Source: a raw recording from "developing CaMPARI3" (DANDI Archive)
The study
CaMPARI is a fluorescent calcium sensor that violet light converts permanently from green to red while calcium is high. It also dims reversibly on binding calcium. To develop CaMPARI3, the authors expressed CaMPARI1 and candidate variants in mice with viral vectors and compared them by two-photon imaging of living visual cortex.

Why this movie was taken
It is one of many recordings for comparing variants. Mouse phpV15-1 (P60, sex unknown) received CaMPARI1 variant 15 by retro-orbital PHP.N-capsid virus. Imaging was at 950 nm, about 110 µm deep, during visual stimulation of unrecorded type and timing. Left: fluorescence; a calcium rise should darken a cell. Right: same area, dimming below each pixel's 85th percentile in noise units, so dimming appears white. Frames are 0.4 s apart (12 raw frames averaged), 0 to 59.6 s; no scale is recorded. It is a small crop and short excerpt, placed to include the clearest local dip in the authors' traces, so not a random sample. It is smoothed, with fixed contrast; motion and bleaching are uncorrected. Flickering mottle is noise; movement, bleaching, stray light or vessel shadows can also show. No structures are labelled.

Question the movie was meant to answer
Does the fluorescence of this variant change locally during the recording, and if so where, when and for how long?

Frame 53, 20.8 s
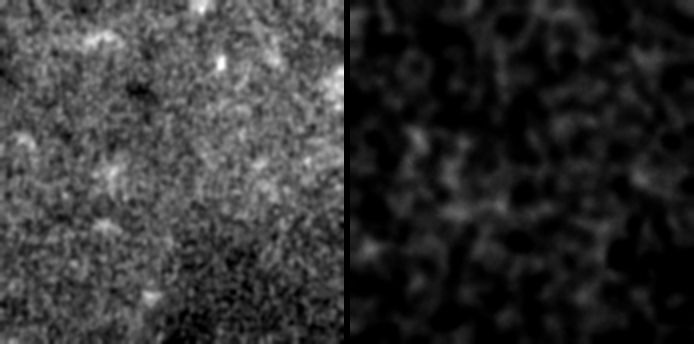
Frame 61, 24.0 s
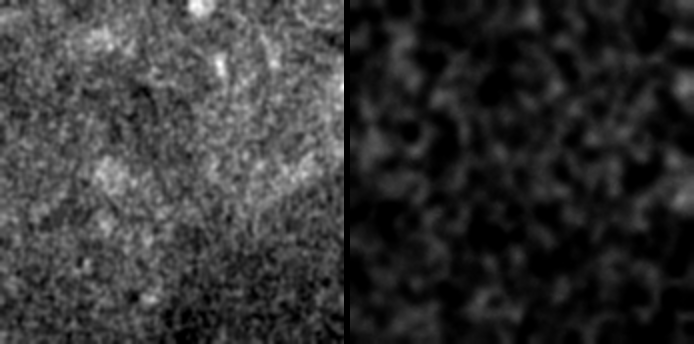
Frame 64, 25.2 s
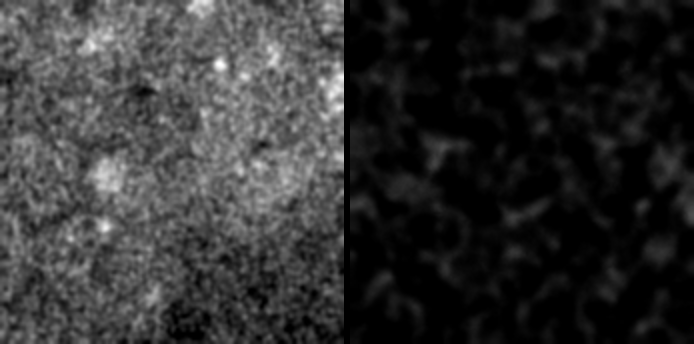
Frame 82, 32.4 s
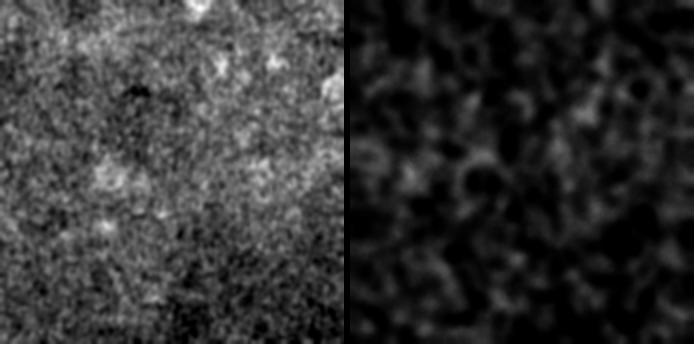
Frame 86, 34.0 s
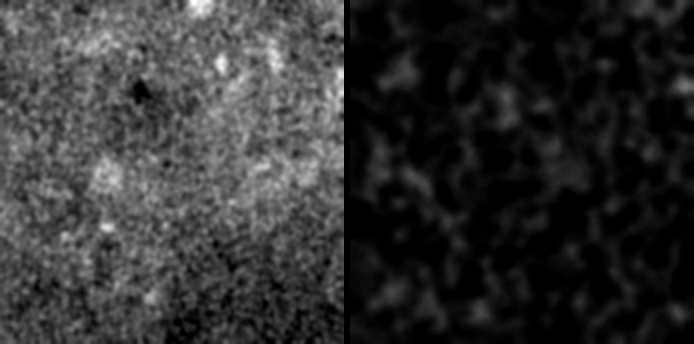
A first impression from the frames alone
Near-complete, cell-shaped dip that reverses unusually quickly for CaMPARI1. Seen: the soma merges with neuropil near 28 s, a cell-sized patch still covers it at 28.8 s when the rest of the map is only weakly dim, and by 30.4 s it is bright again. Known: the notes cite purified CaMPARI1 calcium release at 0.29 per second. Inference: either variant 15 releases calcium faster in the warm brain, or the dip is partly a brief depth shift. Fast release would be a useful property of the variant.

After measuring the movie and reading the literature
A brief calcium dimming in one neuron
One brain cell carrying a calcium sensor that darkens during activity faded into its surroundings for about two seconds and recovered about two-thirds of the way soon after, a speed that body temperature alone could explain and that does not show the sensor variant to be special.

What cannot be tested here comes first: there is no parent CaMPARI1 control, no spike record, no volume scan and no raw 30 Hz data. Whether variant 15 itself releases calcium quickly is therefore open.

What is seen is one cell and one clear dip. A presumed soma left of centre loses nearly all contrast with its neuropil at 28 s: soma minus ring falls from 25.7 to 3.6, is 18.0 by 29.6-31.2 s, and back to 24.4 later. The fall is 19.4 units from the median, where 300 control disks never fell more than 7.9. It fills the cell and stops at its edge. 'Near-complete' describes contrast; the fluorescence itself drops perhaps 22-38%, depending on an unrecorded offset. Averaging and smoothing can only broaden such a dip, though the excerpt was chosen to contain one.

Did the cell leave the focal plane? At that moment landmarks were as sharp as usual and shifted by at most 0.1 px. Against this, the measure would miss mild defocus, and cell contrast tracks sharpness weakly across the clip (r 0.34), though that predicts almost none of this dip. A short calcium rise is the best reading, but inferred.

The first reader was struck by the speed. Half-recovery takes about 1.1 s, and the cited 0.29 per second for purified CaMPARI1 is correct. For this dip alone, however, a 3.45 s time constant mimics the measured fit in 23% of simulations, and a slower tail remains. Pooling three dips gives 1.5 s, mimicked in 5%, but two of those dips are weak or less clean. So recovery faster than the purified rate is likely, not proven.

Even so, that need not be a property of the variant. GCaMP6f speeds 4.6-fold from 20 to 37 C; the same factor would bring CaMPARI1 to about 0.75 s, provided its rate was measured near room temperature. Another variant 15 animal has a cell recovering in about 2 s, with one dip at 4.5 s. I first took dips in variants 14 and 10 as evidence that the speed is shared. Closer checks weakened that: the single variant 14 dip coincides with tissue motion, and the single variant 10 dip is weak and at the crop edge. Unflagged cell-confined dips remain in 3 of 5 other movies.

The nearest paper, PMC9871923, already reports reversible CaMPARI1 dimming in mouse visual cortex under nearly the same imaging conditions. All that is left as new is a rough recovery time for one cell. The observation stands; a claim of fast release needs parent CaMPARI1 beside variant 15, at matched temperature, with known spikes.

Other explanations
1. Variant 15 releases calcium faster than CaMPARI1 at the same temperature: about 10% (compatible with a calcium cause). For: joint tau below 3.45 s in 1 cell; a CaMPARI1 double mutant with four-fold faster release exists. Against: temperature suffices; a second variant 15 cell gives tau 2.0 s jointly, with one dip at 4.5 s and its cleanest dip by focus (frame 108) among the slow ones. The comparison with other variants is weak: 1 variant 10 dip (tau 0.5 s; soma-only 1.5) at the crop edge and 1 variant 14 dip (0.7-0.9 s) confounded by motion.
2. Brief depth shift or tissue motion: about 8%. For: no volume scan; my sharpness measure is insensitive to mild defocus (a 1 px blur moves it only about 1 SD, a 2 px blur about 3 SD); the strong variant 14 dip does coincide with motion. Against: at frame 71 landmarks are as sharp as usual, nearly unshifted, and change in mixed directions.
3. Vessel shadow or absorber above the cell: about 1%. Footprint is round, cell-filling and ends at the cell edge.
4. Noise: under 1% for the 28 s dip.
5. Neuropil contamination: ring changes about 1 unit against a roughly 20-unit fall; background subtraction does change fitted tau.

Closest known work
Nearest: PMC9871923 (opened). CaMPARI1 and 2 in mouse V1 at 950 nm, 30 Hz, 512 px; fluorescence decreases in some neurons during 4 s gratings, with example traces in Fig. 4A by its caption (figure not viewed). Same phenomenon; differs in construct, and no recovery time in the passages read. Left as new: only a rough recovery time for one variant 15 cell.
PMC6202339 (opened): purified k_off 0.29 per s for CaMPARI1, 1.43 for CaMPARI2; four-fold faster CaMPARI1 W391F-V398L; neuronal kinetics differ from stopped flow. Not variant 15.
PMC5138832 (opened at passages): GCaMP6f off rate rises 4.6-fold from 20 to 37 C. Different, positive-going sensor.
PMC10570384 (opened at passages): CaMPARI2 photoconversion; dynamic recording only mentioned.
PMC10234427 (not opened): jGCaMP8f variants.
Fosque 2015, the original CaMPARI paper, did not come up in the searches.

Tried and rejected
- My own first claim that all five other movies repeat the dip, and that variants 14 and 10 show the speed is shared, did not survive per-event checks: variant 14 coincides with motion, one variant 15 movie shows a broad band, variant 10 is weak and at the edge. Withdrawn.
- Depth shift: not seen at frame 71, but the measure misses mild defocus.
- Averaging or excerpting: averaging 12 frames and 0.4 s smoothing broaden the dip and blur its onset; they cannot create a cell-shaped dip or make recovery look faster than it is. Excerpting for the clearest dip biases how often and how large such dips seem. Right-panel thresholding and gamma exaggerate how abruptly the patch vanishes, so the left panel was measured.
- Exact tau rejected: single-dip fits depend on window and background; fitted fall durations reached the lower limit in several fits.
- The rec_15979590 dip (tau 0.2 s) not used as evidence.
- Raw unaveraged frames unavailable, so the first reader's proposed fit could not be run.

